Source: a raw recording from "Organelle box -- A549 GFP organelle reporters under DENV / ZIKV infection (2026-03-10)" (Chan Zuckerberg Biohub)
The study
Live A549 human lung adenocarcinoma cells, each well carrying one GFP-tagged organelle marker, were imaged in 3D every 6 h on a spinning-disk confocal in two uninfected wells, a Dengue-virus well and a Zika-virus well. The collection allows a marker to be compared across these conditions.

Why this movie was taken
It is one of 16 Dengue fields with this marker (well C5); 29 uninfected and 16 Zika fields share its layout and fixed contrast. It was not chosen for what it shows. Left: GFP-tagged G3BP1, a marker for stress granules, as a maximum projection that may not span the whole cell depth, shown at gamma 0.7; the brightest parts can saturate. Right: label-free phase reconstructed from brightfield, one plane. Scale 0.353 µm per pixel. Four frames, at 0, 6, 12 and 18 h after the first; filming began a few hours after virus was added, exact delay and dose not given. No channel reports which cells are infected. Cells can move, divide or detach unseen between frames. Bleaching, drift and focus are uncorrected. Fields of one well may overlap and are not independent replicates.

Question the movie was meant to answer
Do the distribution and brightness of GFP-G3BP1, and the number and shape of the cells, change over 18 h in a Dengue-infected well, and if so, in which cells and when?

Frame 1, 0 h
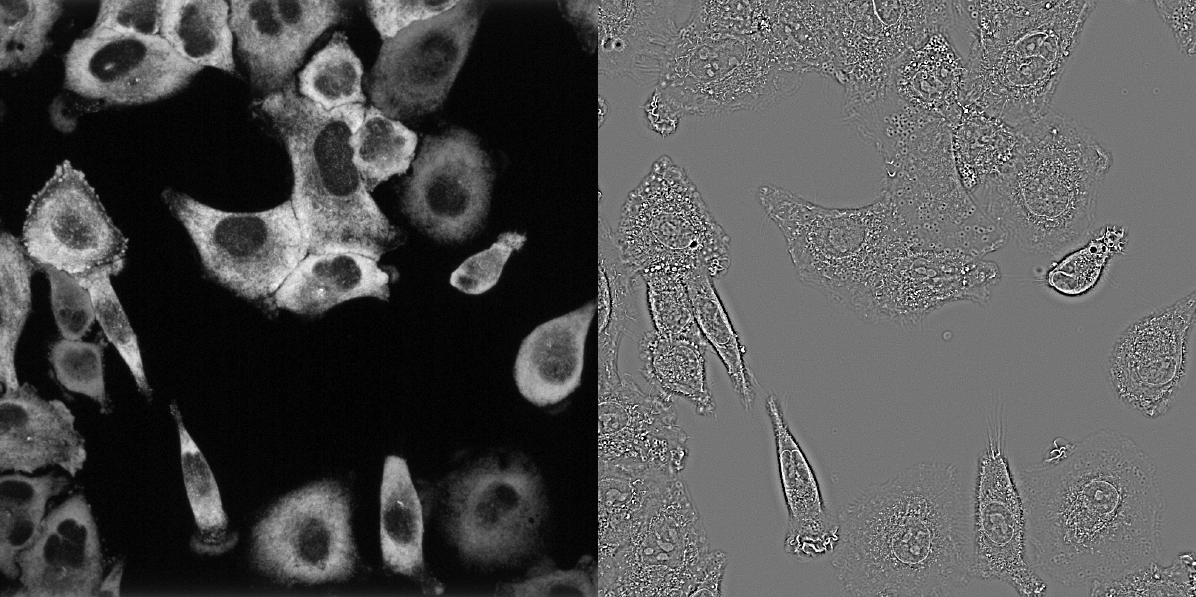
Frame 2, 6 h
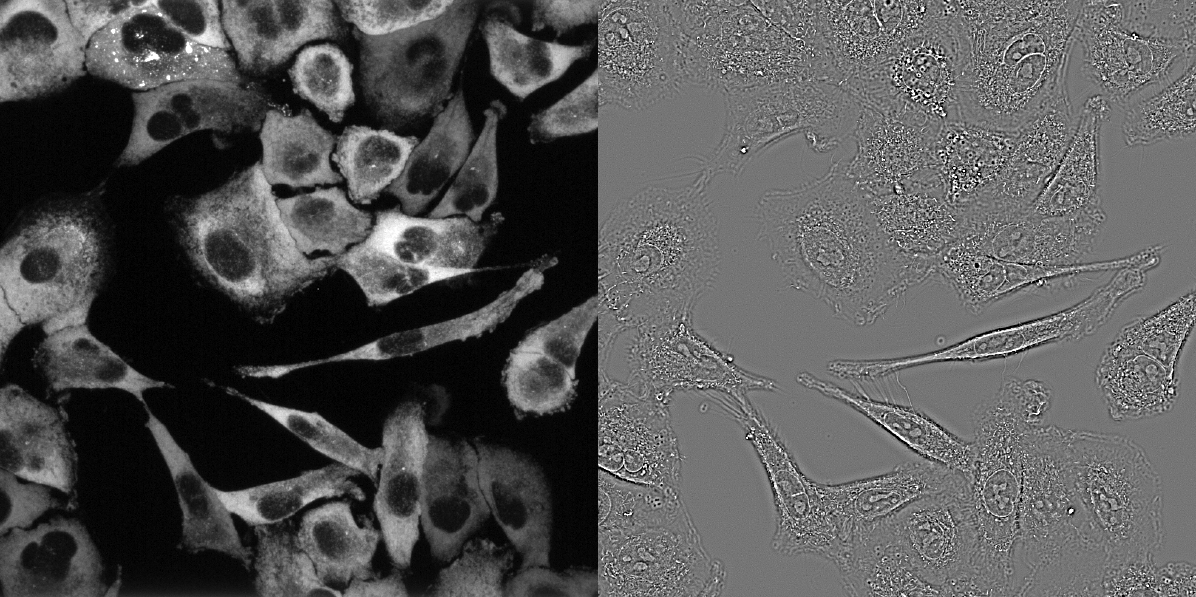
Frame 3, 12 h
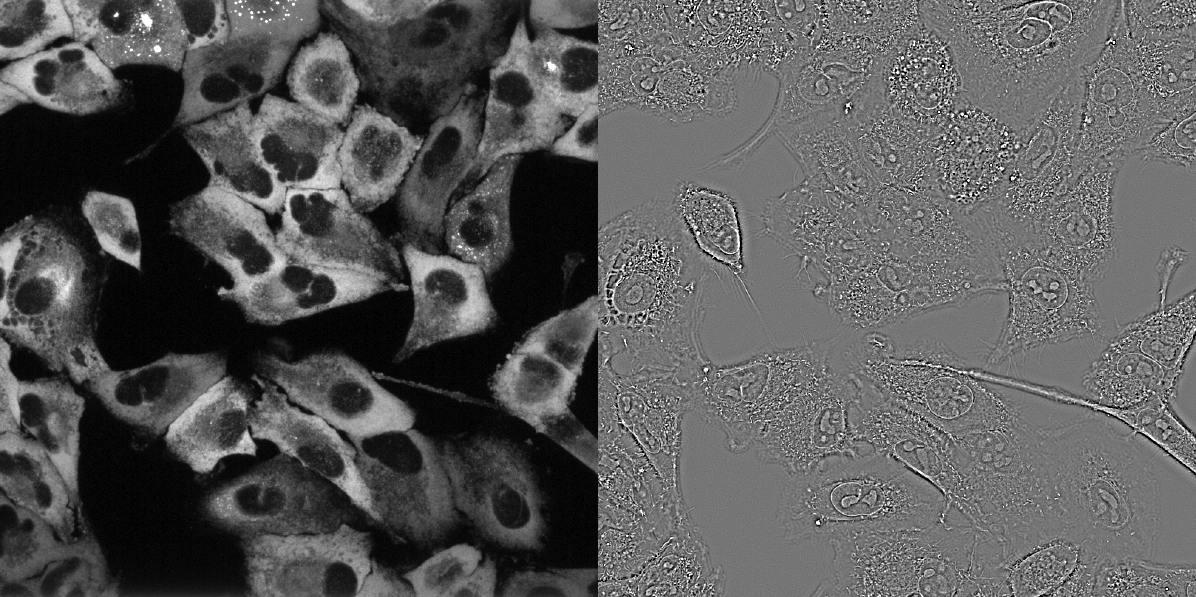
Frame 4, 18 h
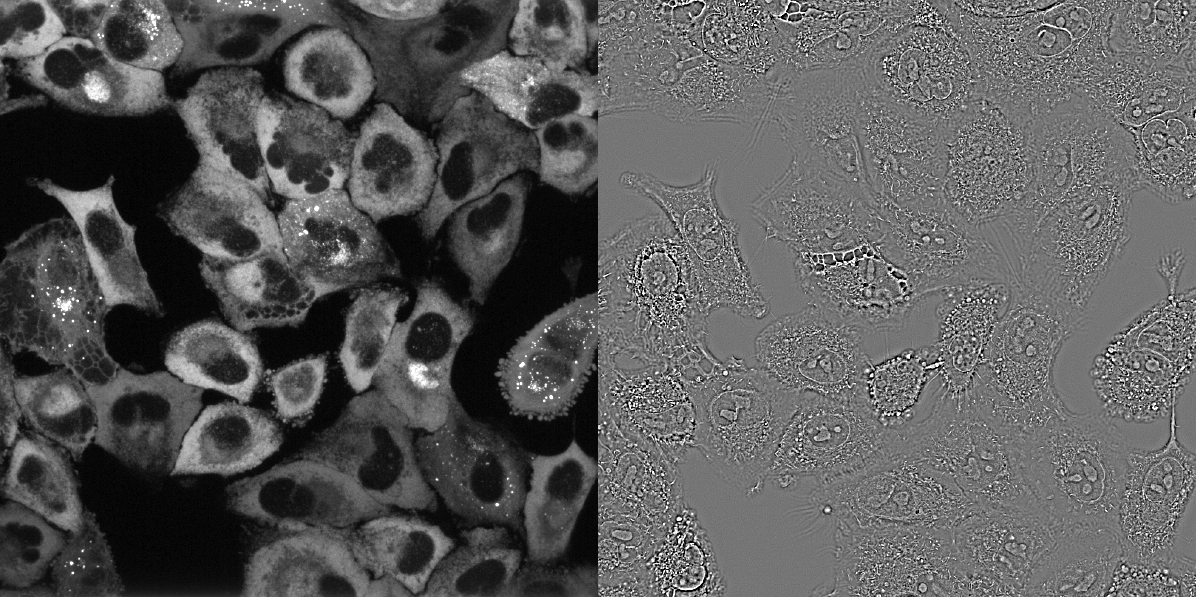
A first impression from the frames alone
G3BP1 gathers in one very bright, grainy juxtanuclear mass while the rest of the cytoplasm stays smooth. Frames: these cells hold a single compact mass against one side of the nucleus, with few scattered foci elsewhere. The pattern is in one cell at 12 h and several at 18 h, and the notes found nothing as large in three uninfected fields. Established knowledge: ordinary stress granules are usually many and dispersed, while aggresomes and flavivirus replication membranes can be perinuclear. Inference: G3BP1 may be concentrated at a viral compartment, in an aggresome, or in stress granules collected along microtubules toward the centrosome. The grainy texture suggests packed small units rather than one smooth body.

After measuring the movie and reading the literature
Stress-granule protein gathers beside nucleus in Dengue-well cells
By 18 h, 4 cells in 2 of 3 fields of one Dengue-infected well show the stress-granule protein G3BP1 as one bright clump about 6 micrometres across beside the nucleus, and none was seen in two uninfected fields, too few cells to prove that infection causes it.

No test here shows which cells are infected or what the masses contain; the tests that would decide cannot be run on these files. What follows separates the seen from the inferred.

G3BP1 is normally spread through the cytoplasm and condenses into scattered stress granules when translation stalls. The reader saw one bright mass beside the nucleus. It is real in 2 cells of roughly 40 in this field at 18 h. The masses cover 28 and 32 µm², about 6 µm across, and stand 1.5-1.65 times above even the brightest nearby cytoplasm, with clipped peaks. The rest of the cytoplasm is smooth. The 12 h example is small (9 µm²) and shares its cell with fine foci; the upper-right example at 18 h is a loose patch. Graininess is at the pixel limit.

Counting the fields opened, 4 cells in 2 of 3 Dengue fields have a compact mass at 18 h; DENV_5 also has one at 12 h. DENV_2 shows only loose clusters. Two uninfected fields have none at the strict cut, though looser cuts give single early hits. The uninfected fields hold less cell area, so zero against four could arise by chance about one time in six (arithmetic on). All Dengue fields are from one well. The Zika field has granules gathered beside the nucleus but no compact mass; one field cannot establish a difference between the viruses.

Thick cytoplasm is unlikely, because a maximum projection does not add up depth. But projection and saturation could fuse granules lying at different depths, so a single body is not shown.

The favoured reading, about even odds, is that G3BP1 collects where flaviviruses gather remodelled membranes. In print, Dengue and Zika replicate in perinuclear ER compartments, Zika and West Nile vesicles cluster on one side of the A549 nucleus as an aggresome-like body, and G3BP1 overlaps Zika dsRNA. The main rival is plainer: scattered granules coalesce or are carried inward. Two cells in this field show both a cluster and scattered granules, and one DENV_5 cell seems to go from mass plus dots to mass alone. Cell A showed no dots at 12 h, only a dim juxtanuclear zone. Six-hour gaps settle neither.

No paper accompanies the data. The nearest one opened is PMC6613768, G3BP1 at Zika dsRNA in fixed Huh7 cells. What remains new is the compact form in live cells of a Dengue well, so I score it as a new case of a known kind. Blind counts over all 16 Dengue, 16 Zika and 29 uninfected fields come first, then staining for dsRNA, NS3, gamma-tubulin and eIF3.

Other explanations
1. Ordinary stress granules coalesced, carried to the cell centre, or fused only in the image (about 30%). For: cells with both a cluster and scattered granules are common in the Dengue and Zika wells; a DENV_5 cell with mass plus foci at 12 h is followed at about the same place by one with mass only at 18 h (identity not proven). A maximum projection stacks granules from different depths, and clipping merges them. Against: cell A showed no scattered granules at 12 h, though 6 h could hide them; B could not be traced.
2. Aggregate in a sick or overexpressing cell, unrelated to infection (about 15%). For: the abnormal rounded DENV_5 cell, and the small uninfected sample. Against: no strict hit in either uninfected field.
3. Thick cytoplasm, indented nucleus or display (about 5%) for the two main masses. Against: a maximum projection does not sum thickness, edges are abrupt, contrast is fixed, and indented nuclei without masses are seen in uninfected cells. It may explain faint smooth bays such as (62, 403) and (255, 285), not counted.
A well effect cannot be excluded: one Dengue well, one Zika well.

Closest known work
NEAREST: PMC6613768 (opened, passages): same - G3BP1, diffuse in mock cells, colocalises strongly with dsRNA in ZIKV-infected cells and co-sediments with replication complexes. Differs - ZIKV, fixed Huh7, 24 h, not described as one compact mass in the passages read. What is left as new: the compact juxtanuclear form seen live in A549 cells of a Dengue well.
PMC13288479 (opened, passages): same - A549; WNV/ZIKV vesicles form one asymmetric juxtanuclear aggresome-like cluster at the MTOC; G3BP1 granules in ~30% of WNV-infected cells. Differs - not DENV; passages read do not put G3BP1 in the cluster. The Fig. 2J caption (G3BP1, dsRNA, NS3) could bear on it but the figure was not seen.
PMC10754076 (opened, passages): ZIKV and DENV concentrate ER in perinuclear main replication compartments, live imaging; no G3BP passage returned; movement reported independent of microtubules.
PMC4081823 (opened, passages): DENV-2; G3BP1 colocalises with viral RNA in cytoplasmic puncta, fixed HuH-7.
PMC8857493 (opened, passages): with VCP inhibited in infected cells, G3BP puncta overlap dsRNA and lie next to NS3 of convoluted membranes; SGs also in DENV cells on VCP/NPL4 loss.
PMC10830107 (opened, passages): G3BP1 condenses WNV/ZIKV/SARS-CoV-2 RNA.
PMC11962251 (opened, passages; review): flaviviruses recruit G3BP1 to replication sites; DENV induces delayed SGs.
PMC12282152 (abstract only): SHFV recruits G3BP1 to replication sites.

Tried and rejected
A first detector with an unmasked local percentile scored ordinary cytoplasm at cell edges and was discarded; a masked version printed nothing and was rewritten. Cut-offs were chosen after seeing the masses; the full grid is in a check. Folders other2 and other8 were on disk but not opened by me and the viewer refused them. A script could read them: other2 has 3 strict hits at 18 h and other8 none. Their names are only guessed from numbering (DENV_1, uninfected1_8), so they are not counted. Internal variation (CV 0.11-0.14 in A and B, 0.51 in one Zika cluster) was dropped as evidence of a Dengue-Zika difference: clipping lowers it (0.05 in a mass 89% saturated) and Dengue clusters reach 0.32. Tracing single cells back was not used as proof because of the 6 h gaps. Phase shows no distinct body by eye and was not measured.

